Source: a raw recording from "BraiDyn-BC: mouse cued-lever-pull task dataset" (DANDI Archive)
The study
Water-restricted, head-fixed mice learned over 15 sessions to pull a lever with the right forelimb within 1 s of a tone and hold it for water, during imaging of the whole dorsal cortex. The collection was made to relate cortex-wide activity to movement and to changes in behaviour during learning.

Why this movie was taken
It is one excerpt of many, not chosen for its content: training day 4, female VG1-GC#125 (VGluT1-Cre::Ai162, 200 days old), awake. GCaMP6s in excitatory neurons reports population calcium, not single cells, through intact skull. Left panel: blue-excited fluorescence, fixed contrast. Right panel: blue minus violet dF/F against each pixel's 25th percentile in the clip, -6.8% (black) to +40.1% (white); some blood-flow signal remains on vessels. Olfactory bulbs top, visual cortex bottom, left hemisphere left. 199 frames, 0-59.4 s, each averaging 9 raw frames (about 0.3 s), so faster events blur. Scale not recorded. Tone with successful pull 3.8 s; water 4.1 s. Pull bouts: 4.0-6.3, 9.4-12.5, 14.5-15.9, 18.2-19.2, 21.3-22.7, 25.7-27.0, 28.3-31.1, 34.3-34.9, 37.4-39.9, 42.3-42.7, 46.1-51.6, 54.9-56.2, 58.9-59.3 s. Lick contacts occur at 0.3 s and within every bout. Body movement (2-s means, session average 1) is highest at 50-52 s (2.5), 28-30 s (2.1) and 4-6 s (2.0).

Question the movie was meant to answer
Does activity across dorsal cortex change around the tone, water, lever pulls, licks and body movement, and if so where and when?

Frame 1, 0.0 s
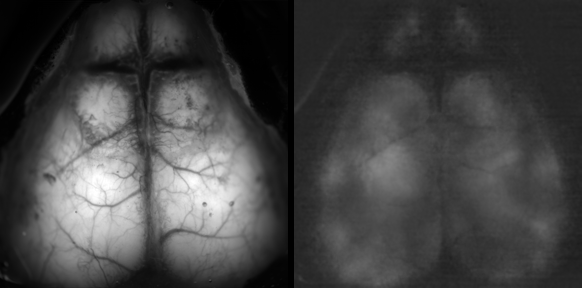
The dorsal cortex of an awake mouse lies under intact skull: olfactory bulbs in front, then frontal and motor cortex, somatosensory cortex, and retrosplenial and visual cortex behind, with the sagittal sinus dividing the hemispheres. VGluT1-expressing excitatory neurons carry GCaMP6s, so when many fire together, calcium enters and the summed fluorescence of their cell bodies, dendrites and axons rises. GCaMP6s decays slowly, so each signal outlasts the spikes behind it. Vessels are dark because haemoglobin absorbs light, and the violet subtraction removes only part of that blood signal.

In a trained mouse, a tone should recruit motor and somatosensory areas for the right forelimb, mainly in the left hemisphere, while licking and whole-body movement should engage broader, more bilateral networks. On day 4 that link is probably still forming. The clip tests which areas change around tone, water, pulls, licks and movement.

Now, before the tone and any pull, the cortex is modestly active and not silent. The strongest patch is in left central cortex, probably limb or trunk somatosensory territory, with weaker activity in the right counterpart, both frontal poles and the lateral margins. A lick follows at 0.3 s, so mouth or postural movement may contribute, but spontaneous activity or calcium lingering from earlier behaviour could also explain it.

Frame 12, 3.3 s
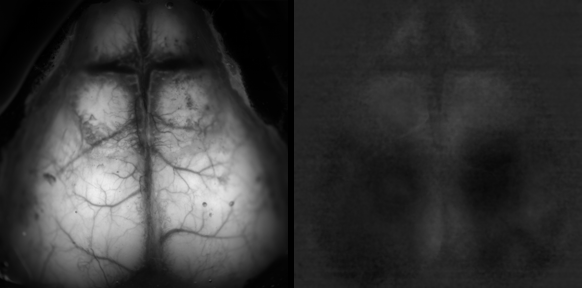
Before any tone or pull, the cortex passes through a sequence of bilateral states, so activity this widespread does not require the task. By 0.6 s, just after the lick, both olfactory bulbs brighten sharply and stay active, with a dip at 1.5 s, until about 2.4 s. Mitral and tufted cells use VGluT1, so a sniffing bout or an odour is a likely cause, though breathing was not measured. Posterior cortex, strongest in lateral visual areas, is active with them but fades by 1.8 s, while frontal and lateral cortex drops below baseline. That drop could mean less firing or leftover blood signal.

At 2.7 s a mirror-image band lights up from anterolateral motor cortex back along lateral somatosensory cortex, suggesting mouth or whisker movement, or a spontaneous wave. By 3.3 s it has faded, leaving weak frontal and midline retrosplenial activity, with central somatosensory cortex low, especially on the right.

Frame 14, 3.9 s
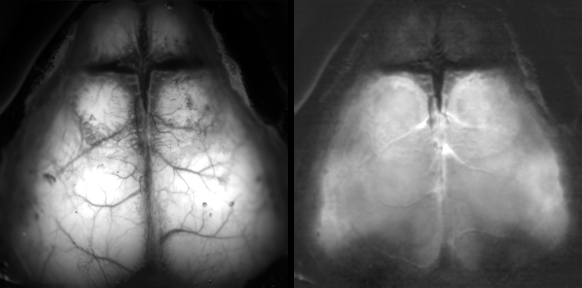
The dorsal cortex switches from its quiet state to near-global excitation around the tone. At 3.6 s both frontal motor areas and the lateral margins are already rising, the right margin more clearly. By 3.9 s excitatory populations across motor and somatosensory cortex are active, while posterior visual cortex and the olfactory bulbs lag well behind. Because the 3.6 s average may include the tone at 3.8 s, the rise could be tone-evoked or could begin earlier with preparation or arousal.

The activity is nearly mirror-symmetric, without the left forelimb bias expected from a right-limb command alone. Arousal plus orofacial and postural preparation is probably mixed with pull initiation, since the bout starts at 4.0 s. The far posterolateral signal could include auditory cortex, but barrel cortex is also plausible. The sharp brightening along the sinus and large veins probably reflects residual blood signal or slight motion, not neurons.

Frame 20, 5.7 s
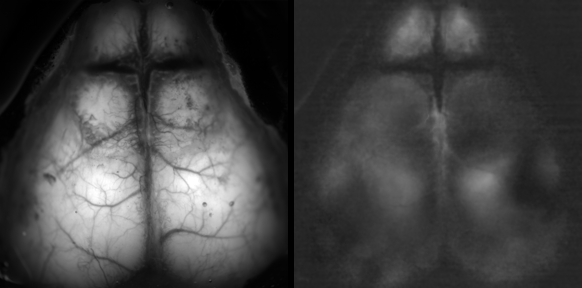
The cortex-wide excitation collapses within about a second, although the pull and its licks continue, so it marks the onset of the behaviour better than its maintenance. Lateral posterior cortex and medial frontal cortex fade first, while lateral frontal and central cortex stay active longer, clearest on the left at 4.5 s. That would suit tongue and jaw control during licking for the water. Posterior visual cortex peaks late and weakly.

From 4.8 s a focus emerges in each central somatosensory cortex, stronger on the right. The right one sharpens through 5.4 s as its surroundings dim, so continued firing explains it better than slow GCaMP6s decay. Being ipsilateral to the lever limb, it probably reflects left-body limb or trunk posture. The lateral pocket beside it, probably barrel cortex, goes dark through reduced firing or a delayed rise in blood volume.

Both olfactory bulbs reactivate from 5.1 s while most cortex declines, suggesting a separate drive, perhaps sniffing around the reward.

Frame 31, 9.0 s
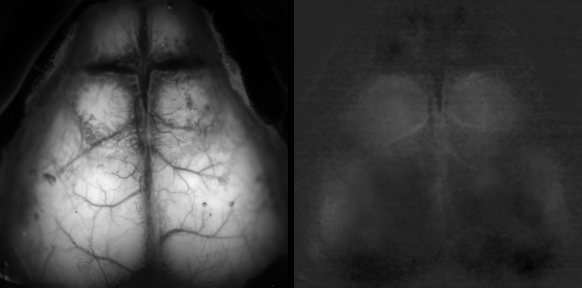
Cortical activity winds down as the pull bout ends at 6.3 s, then frontal motor cortex restarts ahead of the next pull. Both central somatosensory foci are still active at 6.3 s, the left one spreading anterolaterally, but they fade from 6.9 s and are gone by 7.5 s, as expected if limb or postural feedback stops. Small posterior visual patches, strongest on the right, outlast the pull. The olfactory bulbs stay bright until 7.5 s and collapse to baseline by 8.1 s, further separating their drive from pulling and licking.

By 8.4 s most cortex is below baseline, deepest in left central and posterior visual areas. Reduced firing probably contributes, as may delayed blood-volume absorption, although the deepest dip is not where the previous focus was strongest.

At 9.0 s both frontal motor areas rise, with weaker lateral activity, before the pull at 9.4 s and with no listed tone. This suggests preparation or arousal for a self-initiated pull, though brightening vessel edges warn of some blood or motion signal.

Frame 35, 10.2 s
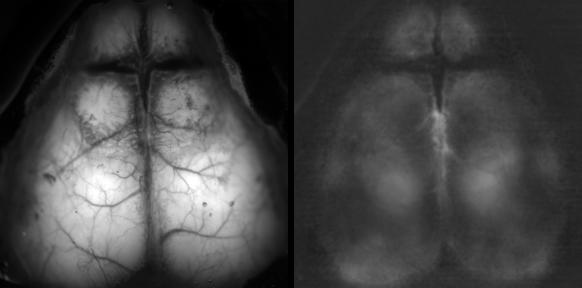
The cortex repeats the burst-then-central-focus sequence of the first pull, this time with no listed tone or water, so self-initiated action or arousal may be enough to trigger it. Both frontal motor areas surge at 9.3 s, around pull onset, with strong lateral somatosensory activity; posterior visual cortex and the olfactory bulbs stay low. Most of the surge is gone by 9.9 s although the pull lasts until 12.4 s. Such a large, abrupt, symmetrical frontal event could also be abnormal synchronous discharge, reported in some other GCaMP6 mouse lines as bilateral events of over 10% dF/F, largest in anterolateral cortex (PMC5604087); that is unproven here.

As motor cortex quiets, the right central somatosensory focus appears at 9.9 s and both are clear by 10.2 s, fitting limb or postural feedback. Posterior visual cortex and both bulbs become active too. The bulbs' return after pull onset without listed water weakens the reward-sniffing idea and suggests a link to the behavioural bout. The lingering sinus brightness is probably vascular.

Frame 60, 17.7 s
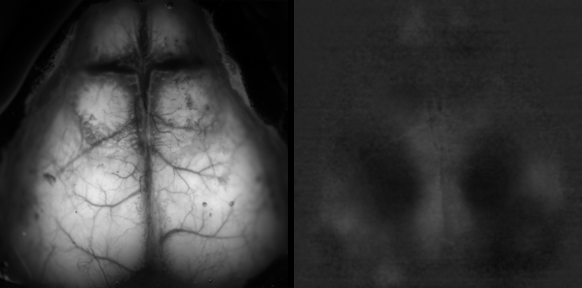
The cortex completes the second action cycle and runs a third, with central somatosensory activity tied to each bout and followed by suppression. During the second pull both central foci persist at 11.4 s, the right extending anterolaterally, perhaps toward forelimb territory. They are weak by 12.6 s, just after release. By 13.8 s most cortex is below baseline, deepest in posterior visual areas, through reduced firing, delayed blood absorption or both.

The third pull opens at 14.4-14.7 s with a smaller bilateral rise in lateral frontal and mouth territory, about half the size of the second burst, while medial frontal and posterior cortex stay lower. The central foci follow, peaking at 15.6-15.9 s, linger weakly at 16.5 s and dip by 17.7 s. The bulbs are active from about 10.2 s and bright by 11.4 s, a second before the second release, but reach full strength only after the third, so release does not set their timing; sniffing could.

At 17.7 s retrosplenial cortex is modestly active beside suppressed somatosensory cortex, as at 3.3 s. Its broad flanks suggest neurons more than the sinus, and this opposition probably marks a pause between movements.

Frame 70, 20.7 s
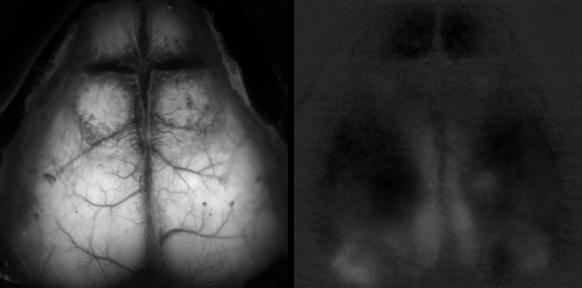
The cortex runs a fourth, briefer action cycle, again without a listed tone or water. Lateral somatosensory cortex, probably barrel territory and strongest on the left, rises first with retrosplenial cortex at 18.0 s, around the pull at 18.2 s, when frontal motor cortex is only weakly active. Frontal and lateral areas are then active together on both sides at 18.3-18.6 s. Repeated alignment with pull onset favours a behavioural link, without excluding abnormal discharge.

By 19.2 s, as the lever is released, activity has become diffuse and shifted toward central, lateral and posterior areas, while both bulbs switch on. Lateral, probably barrel, cortex, left posterior visual cortex and the bulbs outlast the pull at 19.8 s, perhaps reflecting whisking and sniffing. No sharp pair of central foci forms, so these may need longer limb or postural engagement.

The sinus and large veins reverse from bright to dark by 19.2 s, so delayed blood absorption probably deepens the widespread dip at 20.1-20.4 s. At 20.7 s retrosplenial cortex rises on both flanks of a dark sinus, strengthening the neuronal reading of this pause state; the bulbs and left somatosensory cortex are low, and a faint right central focus reappears before the next pull.

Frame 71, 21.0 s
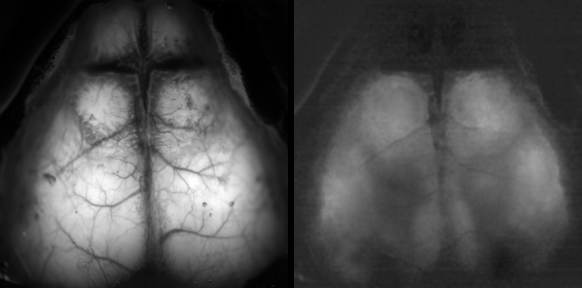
Frontal motor and lateral somatosensory cortex leave the pause state and fire together on both sides just before the fifth pull, which starts at 21.3 s with no listed tone. Within one 0.3-s step both frontal areas and both lateral margins, probably barrel and mouth territory, rise to about 13-19% above baseline, without a consistent side bias. This lead, also seen before the second pull, suggests preparation or arousal for a self-initiated action, although small whisker, face or postural movements could begin before the lever moves.

The sinus and large veins stay darker than the cortex beside them, unlike in earlier bursts, so a vascular flash does not explain this rise and excitatory firing is the better reading. Retrosplenial cortex remains modestly active, through continued firing or slow GCaMP6s decay, so the pause and preparatory states overlap. Left central somatosensory cortex, right posterior visual cortex and the olfactory bulbs lag, as at earlier pull onsets.

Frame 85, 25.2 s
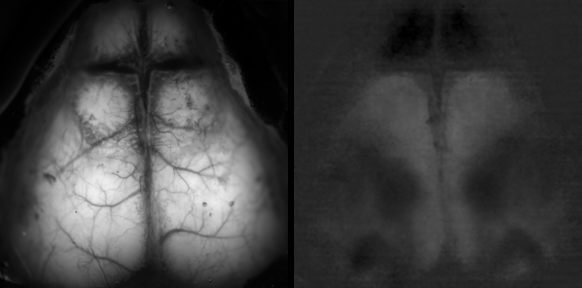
The cortex completes a fifth action cycle and is already setting up a sixth. The frontal and lateral burst peaks at 21.3 s, as the pull begins, near 25-30% on both sides, and falls to about a third of that by 21.9 s. The sinus and large veins flash with this peak and stay bright at 21.6 s while the cortex fades, so brain or vessel motion as the pull starts probably explains the flash. By 22.5 s medial frontal cortex has gone quiet and both central somatosensory foci are active. The left is now the stronger, fitting right-limb feedback, so the earlier right bias was not a fixed feature of the pull.

After release at 22.7 s the foci fade and the bulbs switch on, staying bright at 23.7 s but dark by 24.6 s. Suppression reaches frontal and lateral cortex first (23.7 s) and posterior visual cortex later (24.6 s), echoing the order of activation. Delayed blood absorption, reduced firing or both could do this.

At 25.2 s frontal motor and retrosplenial cortex form one active medial strip flanking dark central somatosensory cortex, so pause and preparation again overlap 0.5 s before the next pull.

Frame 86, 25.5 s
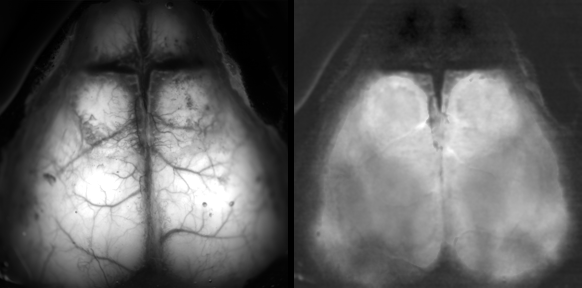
Excitatory neurons across nearly the whole dorsal cortex fire together within one 0.3-s step, turning the weak medial strip of 25.2 s into the sixth burst. Both frontal motor areas lead at about 30% above baseline, joined by midline cortex, lateral somatosensory margins and posterolateral cortex, the last two more strongly on the right. The pull starts at 25.7 s with no listed tone, so this average may straddle preparation and the first movement.

Central somatosensory cortex jumps too, staying below frontal and midline cortex but above the left barrel territory; left posterior visual cortex rises least. The burst therefore seems to add a widespread drive to the medial pattern already present, as arousal, shared thalamic and cortical input or abnormal discharge might do. GCaMP6s rises fast enough to follow such a drive, but only population firing is resolved. The olfactory bulbs stay low, which argues against a simple illumination change.

Veins joining the sinus flash along their edges, so some movement or blood signal is mixed in, unlike at 21.0 s, but the broad rise between vessels is better explained by neurons.

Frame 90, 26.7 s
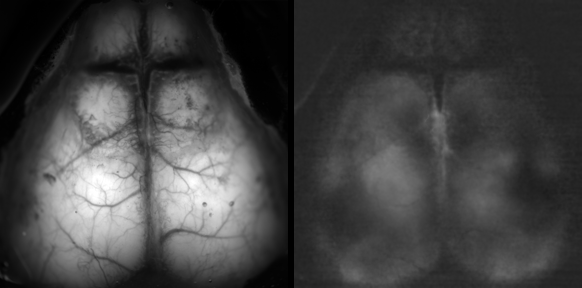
The excitatory drive behind the sixth burst stops early in the pull, and limb-related somatosensory populations then start firing on their own. From 25.5 to 26.1 s activity falls steeply across the cortex, probably as calcium clears after firing drops, with some blood absorption possible. Medial frontal cortex quiets first, while lateral frontal cortex lingers, more clearly on the left, which would suit licking.

Posterior visual cortex stands out on both sides at 26.4 s and is already fading at 26.7 s. Both central somatosensory foci then rise between 26.4 and 26.7 s, so new firing, not slow indicator decay, explains them. The left is stronger, as in the fifth pull, fitting right-limb feedback while the lever is still held, though trunk posture could contribute. The right focus extends anterolaterally beside a dark pocket, probably barrel cortex.

The sinus stays bright to about 26.1 s as the neighbouring cortex dims, supporting a vascular or motion origin. The bulbs return only to about baseline, with no clear activation yet.

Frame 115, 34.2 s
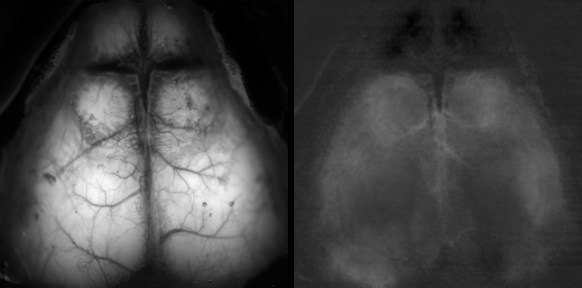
The cortex runs a long, movement-rich seventh cycle, then a suppression, and is recruited gradually for an eighth pull. Both central somatosensory foci peak at 27.0-27.3 s, around lever release, and stay active with the bulbs through 28.5 s while frontal cortex falls quiet. This corrects my link between the foci and lever holding: limb or trunk movement fits better, and body movement is high at 28-30 s.

Lateral frontal and lateral somatosensory populations stay near baseline as the seventh pull starts (28.3 s). They fire on both sides only from 28.8 s, peaking at 29.1 s, as licking begins, so the lever alone does not recruit them here and tongue or jaw movement could. At 30.6 s frontal cortex has quieted, the foci are strong, and posterior visual cortex is more active than in earlier cycles, perhaps through arousal or sight of the moving limbs. Lateral frontal cortex is active again at 31.8 s, after release; mouth movement is possible, though no lick contact is recorded.

Central and lateral somatosensory cortex are suppressed at 33.0 s, sparing medial frontal and anterior midline cortex. Frontal and lateral areas then climb gradually from 33.3 s to a moderate level at 34.2 s around pull onset (34.3 s), while the bulbs fall well below baseline, again separating their drive.

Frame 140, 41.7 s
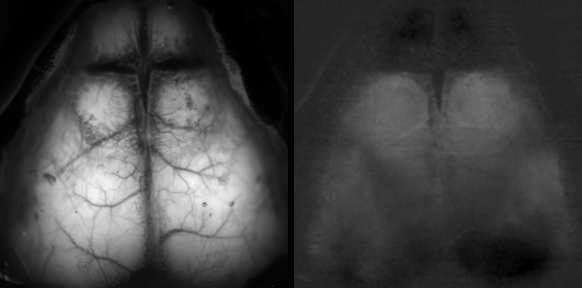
The cortex completes a brief eighth action cycle, fires one of its strongest bursts before the ninth pull, then starts preparing for a tenth. At 35.4 s, after the brief pull, weak central somatosensory foci join lateral frontal and posterior visual activity. By 36.6 s central and posterior cortex are suppressed, while lateral frontal cortex stays weakly active.

At 36.9 s, before the pull at 37.4 s and with no listed tone, lateral frontal motor and probable barrel populations fire on both sides, peaking at 37.2 s near 40% above baseline frontally. Central somatosensory and visual cortex stay near baseline, so this burst is regional and precedes lever movement and licking. It is already fading at 37.8 s. Central somatosensory cortex then rises to its own peak at 38.4 s, strongest on the left, as lateral frontal cortex sinks below baseline by 39.3 s. The foci persist, dimmer, after release at 40.5 s, suggesting limb or trunk feedback. The bulbs are bright before release at 39.9 s, so release itself does not trigger them.

At 41.7 s frontal motor cortex rises 0.6 s before the next pull. Right posterior visual cortex is deeply dark, but its sharp edge along a large vein suggests a vascular contribution as well as possible reduced firing.

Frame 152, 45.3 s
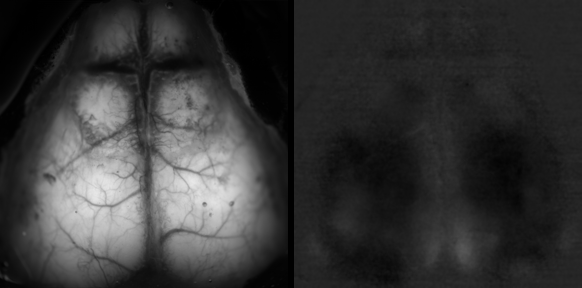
The cortex runs its whole action sequence around a pull lasting only 0.4 s, then settles into the retrosplenial pause state. Frontal and somatosensory populations reach a broad bilateral peak at 42.0 s, just before the pull (42.3 s), and are already falling as the lever moves; right posterior visual cortex stays low, and the sinus flash is probably motion or blood. By 42.9 s, just after release, medial frontal cortex is quiet, and lateral frontal cortex, both central somatosensory foci (the right stronger) and posterior visual cortex are modestly active. The foci therefore do not need a long pull, as I suggested at 20.7 s; limb or postural movement outlasting the lever contact probably drives them.

Both bulbs switch on by 43.5 s and fade by 44.4 s. Suppression begins in the probable barrel cortex, deepens there by 44.1 s, then shifts to central and posterior cortex as lateral frontal cortex briefly recovers. Reduced firing and delayed blood absorption could both contribute. By 45.3 s retrosplenial cortex is active, strongest posteriorly on the right, with no clear frontal preparation 0.8 s before the next pull.

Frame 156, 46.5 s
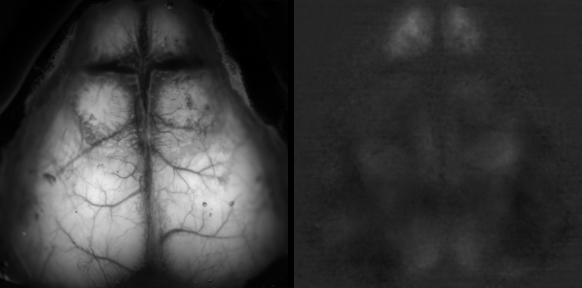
The cortex fires its burst before the lever moves, and the excitation is already collapsing when the long eleventh pull starts at 46.1 s. Frontal motor and lateral somatosensory populations leap from the pause state to a strong bilateral peak by 45.6 s. With the leads before the ninth and tenth pulls, this shows that lever contact does not trigger the burst, and no lick is recorded either; preparation, arousal, unrecorded postural movement or spontaneous discharge could. Shifting bright edges along veins and skull indicate some motion, but low posterior visual cortex and bulbs argue against a uniform artefact.

Activity falls at 45.9 s and is near baseline by 46.5 s, as calcium clears, perhaps with added blood absorption. A right central somatosensory focus, extending anterolaterally, stands out at 46.2 s but is fading by 46.5 s, suggesting brief left-limb or postural feedback. Posterior retrosplenial cortex stays weakly active.

Both bulbs, slightly below baseline at 45.6 s, switch on by 46.2 s, early in the pull. This follows the burst by about 0.6 s, against about 1.5 s after the 42.0 s burst, so the lag varies; sniffing remains a possible drive.

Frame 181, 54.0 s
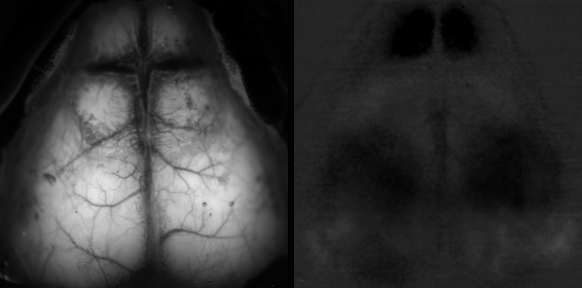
The cortex falls below baseline by 46.8 s with the lever still pulled, then re-enters its sequence in mid-bout, so a single lever bout can contain more than one cycle. From 47.4 s lateral frontal and lateral somatosensory populations are active on both sides as licking begins (47.3 s), 1.3 s after the pull started, which fits tongue and jaw drive; the sinus flash is probably motion or blood. Both central somatosensory foci join by 48.3 s and persist through 51.6 s, while frontal cortex drops to about baseline. Body movement peaks at 50-52 s, so limb or trunk feedback probably sustains the foci, and strong movement does not require broad frontal excitation. Posterior visual cortex is also active, strongest on the left at 51.6 s, perhaps through arousal.

After release at 51.6 s the foci fade and lateral frontal cortex briefly recovers. At 53.1 s frontal motor, probable barrel and retrosplenial cortex burst together on both sides, near 20% above baseline in lateral frontal cortex, with no listed pull, lick or tone and low body movement. A burst therefore does not need lever action; unmeasured face movement, arousal, spontaneous activity or abnormal discharge could drive it. By 54.0 s somatosensory cortex is suppressed on both sides.

The bulbs are dark at 47.7 s, still low at 48.9 s and bright by 50.4 s, a longer lag than after the previous burst.

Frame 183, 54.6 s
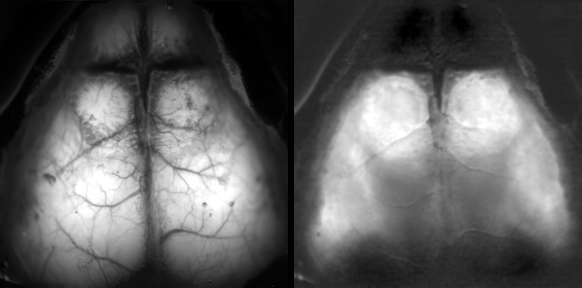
Excitatory neurons in frontal motor and lateral somatosensory cortex burst together on both sides about 0.3 s before the twelfth pull (54.9 s), with no listed tone, so the drive again appears before lever contact. The first hint is lateral: by 54.3 s the probable barrel cortex has recovered from suppression to slightly above its surroundings, more clearly on the right, while frontal cortex is barely changed. Whisker or face movement could therefore precede the burst, though neither was measured.

By 54.6 s the frontal signal is among the strongest in the clip, while central somatosensory and retrosplenial cortex rise only moderately, and posterior visual cortex, which had darkened at 54.3 s, and the bulbs stay low. This regional selectivity argues against a uniform artefact, although bright vessel edges indicate slight motion.

No clear retrosplenial pause state came first, so the burst can also start directly from suppression.

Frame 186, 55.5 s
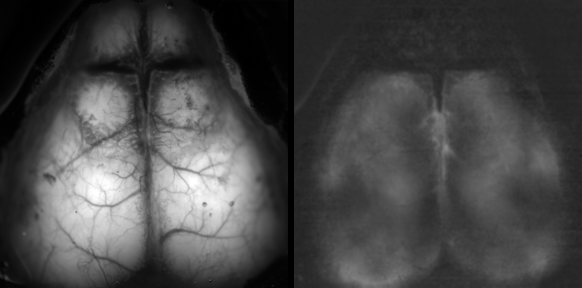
The burst ends as the twelfth pull begins, and excitation passes to central somatosensory and posterior visual populations. Frontal and lateral activity falls steeply from 54.6 to 54.9 s, the pull's start, and continues down to 55.5 s, so most of the drive stopped before or as the lever moved. The signal halves in about 0.45 s, within the roughly 0.4-0.65 s half-decays measured for GCaMP6s in transgenic mice (PMC4177405), so calcium clearance after firing stops can explain the fall without added blood absorption. The sinus stays bright through 55.2 s as the cortex dims, pointing to some vascular or motion signal there.

By 55.5 s medial frontal cortex is quietest among motor areas, while lateral frontal cortex keeps weak activity. Both central foci stand out mainly because their surroundings dim, including the probable barrel cortex, so new limb or postural feedback is only tentative here. Posterior visual cortex does rise, most on the left, having stayed slightly below baseline during the burst.

The bulbs, far below baseline at 54.6 s, recover to about baseline within 0.6 s but are not yet active.

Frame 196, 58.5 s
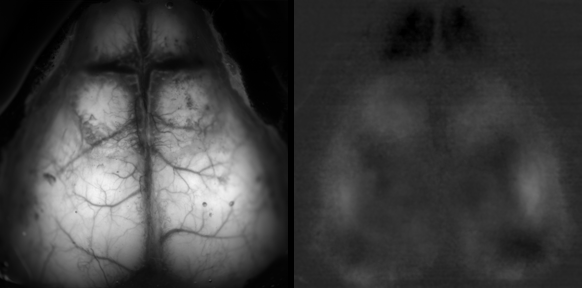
The cortex finishes its twelfth cycle, passes through deep suppression, and is recruited again before the thirteenth pull. At 56.1 s, just before release, both central somatosensory foci hold their activity while frontal and probable barrel cortex drop below baseline. Sustained firing therefore explains the foci better than indicator decay, so limb or postural feedback, only tentative at 55.5 s, now looks likely. The bulbs are already on before release, then fall below baseline by 57.6 s.

By 57.0 s suppression covers most of the cortex, deepest in right lateral somatosensory and posterolateral areas; reduced firing and delayed blood absorption could both contribute. It lifts to near baseline by 57.9 s, without a clear retrosplenial pause state.

At 58.5 s, 0.4 s before the pull, the probable barrel cortex is the most active region on both sides, especially the right, with weaker frontal motor activity. This strengthens the lateral-first lead seen at 54.3 s and suggests whisking or facial movement, though rebound from suppression is also possible.

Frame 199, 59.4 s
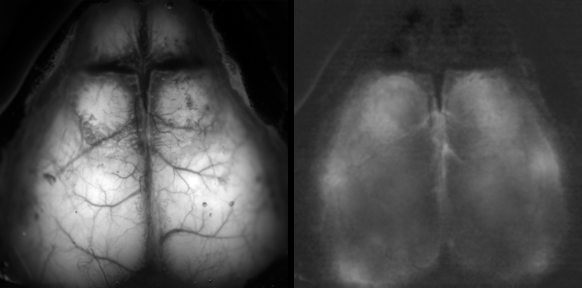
Frontal motor and lateral somatosensory populations turn the weak lateral-first activity of 58.5 s into a thirteenth burst, again with no listed tone. The burst peaks on both sides at 58.8 s, strongest in lateral frontal cortex; that average may straddle pull onset (58.9 s), so only the 58.5 s activity clearly leads the lever. Central somatosensory cortex and the bulbs stay low, arguing against a uniform artefact.

Frontal activity then falls through 59.4 s, remaining higher laterally than medially, while a compact lateral patch stands out on each side. On the right it lies slightly forward of the earlier barrel activity, perhaps mouth cortex engaged by the licking recorded at 59.0-59.3 s. Central somatosensory cortex partly fills in, but no sharp foci form before the clip ends. The sinus stays bright as the cortex fades, probably through vascular or motion signal.

Across the clip, bursts recur around most pulls but one came with no pull or lick (53.1 s), and foci follow with movement; one listed tone and water delivery cannot isolate either's effect.

